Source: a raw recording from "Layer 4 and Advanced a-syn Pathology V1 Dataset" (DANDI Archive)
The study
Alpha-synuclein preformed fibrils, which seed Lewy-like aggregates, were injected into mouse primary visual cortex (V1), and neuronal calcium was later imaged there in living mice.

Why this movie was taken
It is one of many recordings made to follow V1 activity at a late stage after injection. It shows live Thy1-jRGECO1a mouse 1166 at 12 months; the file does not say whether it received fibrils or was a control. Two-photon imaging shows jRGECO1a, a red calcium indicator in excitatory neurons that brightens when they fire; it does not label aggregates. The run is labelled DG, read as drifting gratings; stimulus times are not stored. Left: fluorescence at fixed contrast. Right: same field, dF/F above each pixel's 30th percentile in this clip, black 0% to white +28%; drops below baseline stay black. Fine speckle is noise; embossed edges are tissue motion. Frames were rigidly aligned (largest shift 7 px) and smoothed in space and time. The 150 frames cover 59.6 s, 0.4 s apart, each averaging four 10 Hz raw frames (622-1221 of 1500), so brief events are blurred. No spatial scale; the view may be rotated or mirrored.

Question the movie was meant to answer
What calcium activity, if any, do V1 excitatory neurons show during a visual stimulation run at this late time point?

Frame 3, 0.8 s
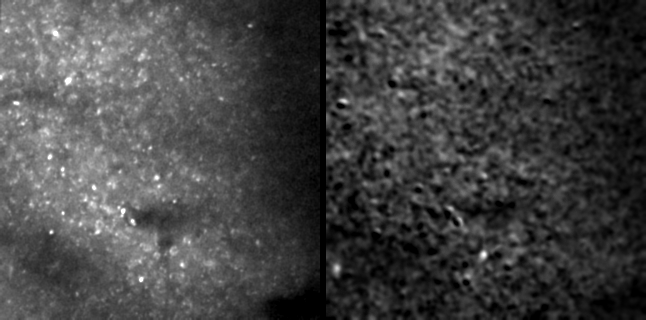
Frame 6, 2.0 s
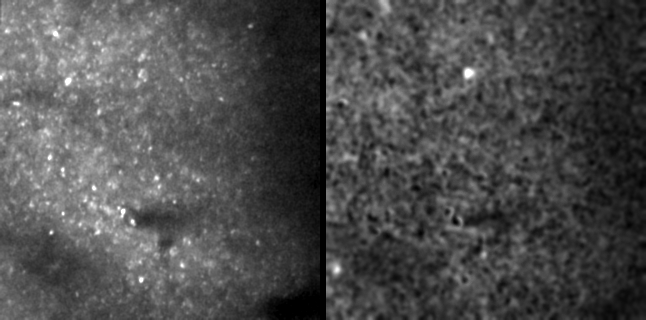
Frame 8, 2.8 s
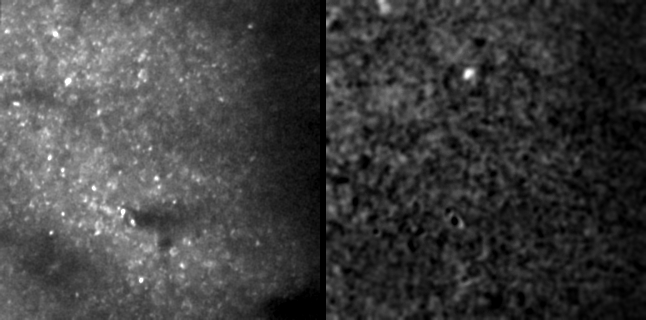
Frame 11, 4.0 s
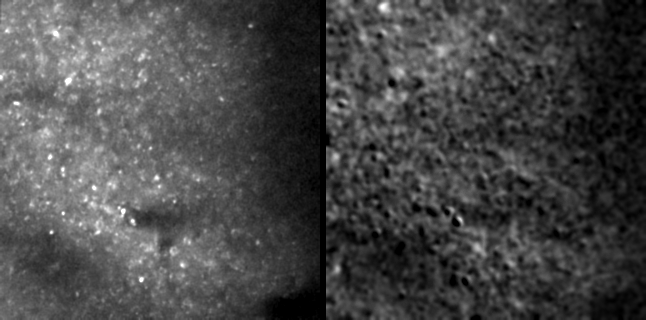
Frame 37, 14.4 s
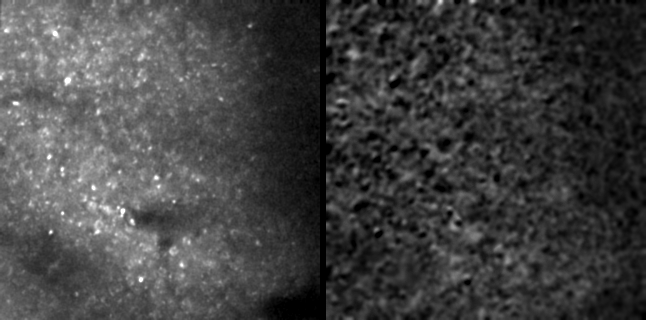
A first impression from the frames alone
Two distant sites repeatedly brighten together, often before the neuropil peak. Seen: both sites are raised at 0.8 to 1.6 s, around 20.4 s, at 44.0 s and at 45.6 s, with weaker hints at 4.8 and 49.2 s. At 20.4 and 44.0 s the rest of the field is still near a trough; the neuropil peaks come near 21.6 and 46 s. The notes treated the sites separately. Inference: they may share an input, belong to one ensemble, or be processes of one neuron, and they may be recruited early in the cycle. Caution: they lie on similar scan lines, so a common displacement or focus change could raise both, and at 10.0 s the spot below the gap is bright without a clear partner.

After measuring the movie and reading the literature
Two V1 spots sometimes flash together, ordinarily
Two separate spots in one mouse's visual cortex brighten together about six times in a minute, but the link vanishes outside the moments that drew attention to them, and equally well-matched pairs turn up in three of four other recordings, so it looks like ordinary shared signal or slight tissue movement.

The test that matters most went against the finding. The pair was chosen because it lit up in certain frames; with those frames removed (110 of 150 left), the two sites correlate at 0.11, or 0.07 after regressing global signal and in-plane motion, matched by a quarter to a third of arbitrary sites. Removing shared components of 218 bright puncta, a stand-in for depth or non-rigid movement, takes it below zero and lowers the full-run value from 0.36 to 0.19-0.26. A planted 70% copy of A's trace was recovered at 0.88, so a strong link would have been found.

What is seen is real brightening at two compact places, 148 px apart. Both rise at 0.8-1.6, 10.0, 20.4, 45.6, 49.2 and 52.8 s. Four of the reader's six times hold. At 4.8 s only A is active; at 44.0 s a third spot, 10 px from B, is lit and B is not. The 10.0 s event does have a partner. Both sites also have solo events.

Evidence for a link remains. Eight of A's eleven events fall within 0.4 s of one of B's, against 2.6 expected from time shifts and at most 6 with the 4 s rhythm preserved. The full-run correlation exceeds that of about 99% of sites, same scan lines included. Held-out coincidence is 4 of 6, p 0.03 and 0.12.

Such pairs are not special. Eight or more shared events occur in 2 of 253 active pairs here and in 3 of 4 other movies, including both other mice (1/236, 3/261, 4/254; none of 254 in the fourth), and 28 of 253 local pairs correlate as well. The pair itself cannot be retested: neither same-mouse movie shows this field.

The lead over the bulk signal is unresolved: 7 of 12 A and 9 of 12 B events, about 0.6 s, p 0.08 and 0.05 against similarly treated sites, and lag 0 without subtraction.

Averaging four raw frames and smoothing over neighbours broadens events and limits lag precision, but affects control sites and shifted traces equally, so it does not explain the excess coincidence. Using 600 of 1500 raw frames could let a few chance events look like a rule.

Cause is untested: stimulus times, depth, cell identity and treatment are unknown, so nothing here bears on pathology. Field-wide drive is plausible because V1 neuropil responds coherently to gratings. One neuron is unlikely, since sibling branches correlate near 0.92. The nearest paper opened, PMC8376248, already describes coactive V1 cells with the same kind of shuffle test. Nothing established is left as new.

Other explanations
1. A specific functional pair or small ensemble (common input). For: 8/11 coincidences; drop-one-event r 0.27-0.36. Against: held-out r -0.08 to 0.11; common elsewhere. About 12%.
2. Depth or non-rigid motion as the main cause. For: puncta components, led by one with 22% of variance, take r to 0.19-0.26; the largest joint event coincides with the largest dy. Against: those components may also carry neural signal; in-plane shift and sharpness regression and same-line controls leave r=0.36; the seed map is not field-wide. About 10%; no depth measurement exists.
3. Processes of one neuron. For: a faint oblique streak meets B at 20.4 s. Against: solo events of both sites; held-out r near 0, while V1 sibling tuft branches correlate near 0.92. About 3%.
4. Early recruitment, a separate claim that can accompany any of these. For: 0.57-0.63 s, kept in held-out events. Against: 7 of 12 and 9 of 12 events only, p 0.05-0.08, unsubtracted lag 0, about 1.5 frames in data smoothed over about 1.6 s. I had suggested subtraction bias; sites treated identically show about 0 lead, so bias alone does not explain it. Unresolved.

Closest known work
Nearest: PMC8376248 (opened, passages): coactive pairs and ensembles in mouse V1 layer 2/3, spontaneous and with gratings, defined by circular-shift surrogates. Same: V1 coactivity and the shuffle test. Differs: many cells, weeks, no synuclein study. Left as new: nothing established, only one unreplicated pair.
PMC8643497 (opened, passages): pair correlations in S1 9 months after striatal fibrils, unchanged when stationary, raised during whisking. Same: synchrony in a fibril model. Differs: area, population statistic, controls.
PMC5519560 (opened, passages): V1 neuropil responses to gratings, coherent to at least 200 um; supports shared drive.
PMC6974354 (opened, passages): sibling tuft branches of V1 layer 5 neurons, r about 0.92.
PMC6181368 (not opened, listing only): Thy1-jRGECO1a line.

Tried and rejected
Rejected as sole cause: in-plane motion; one event (drop-one); 4 s phase locking (shifts reach 6, below 8). Not excluded: depth or non-rigid motion. Failed: finding the field in the other same-mouse movies. Uninformative: unsubtracted lag, 0 at 2049 of 2050 grid sites.

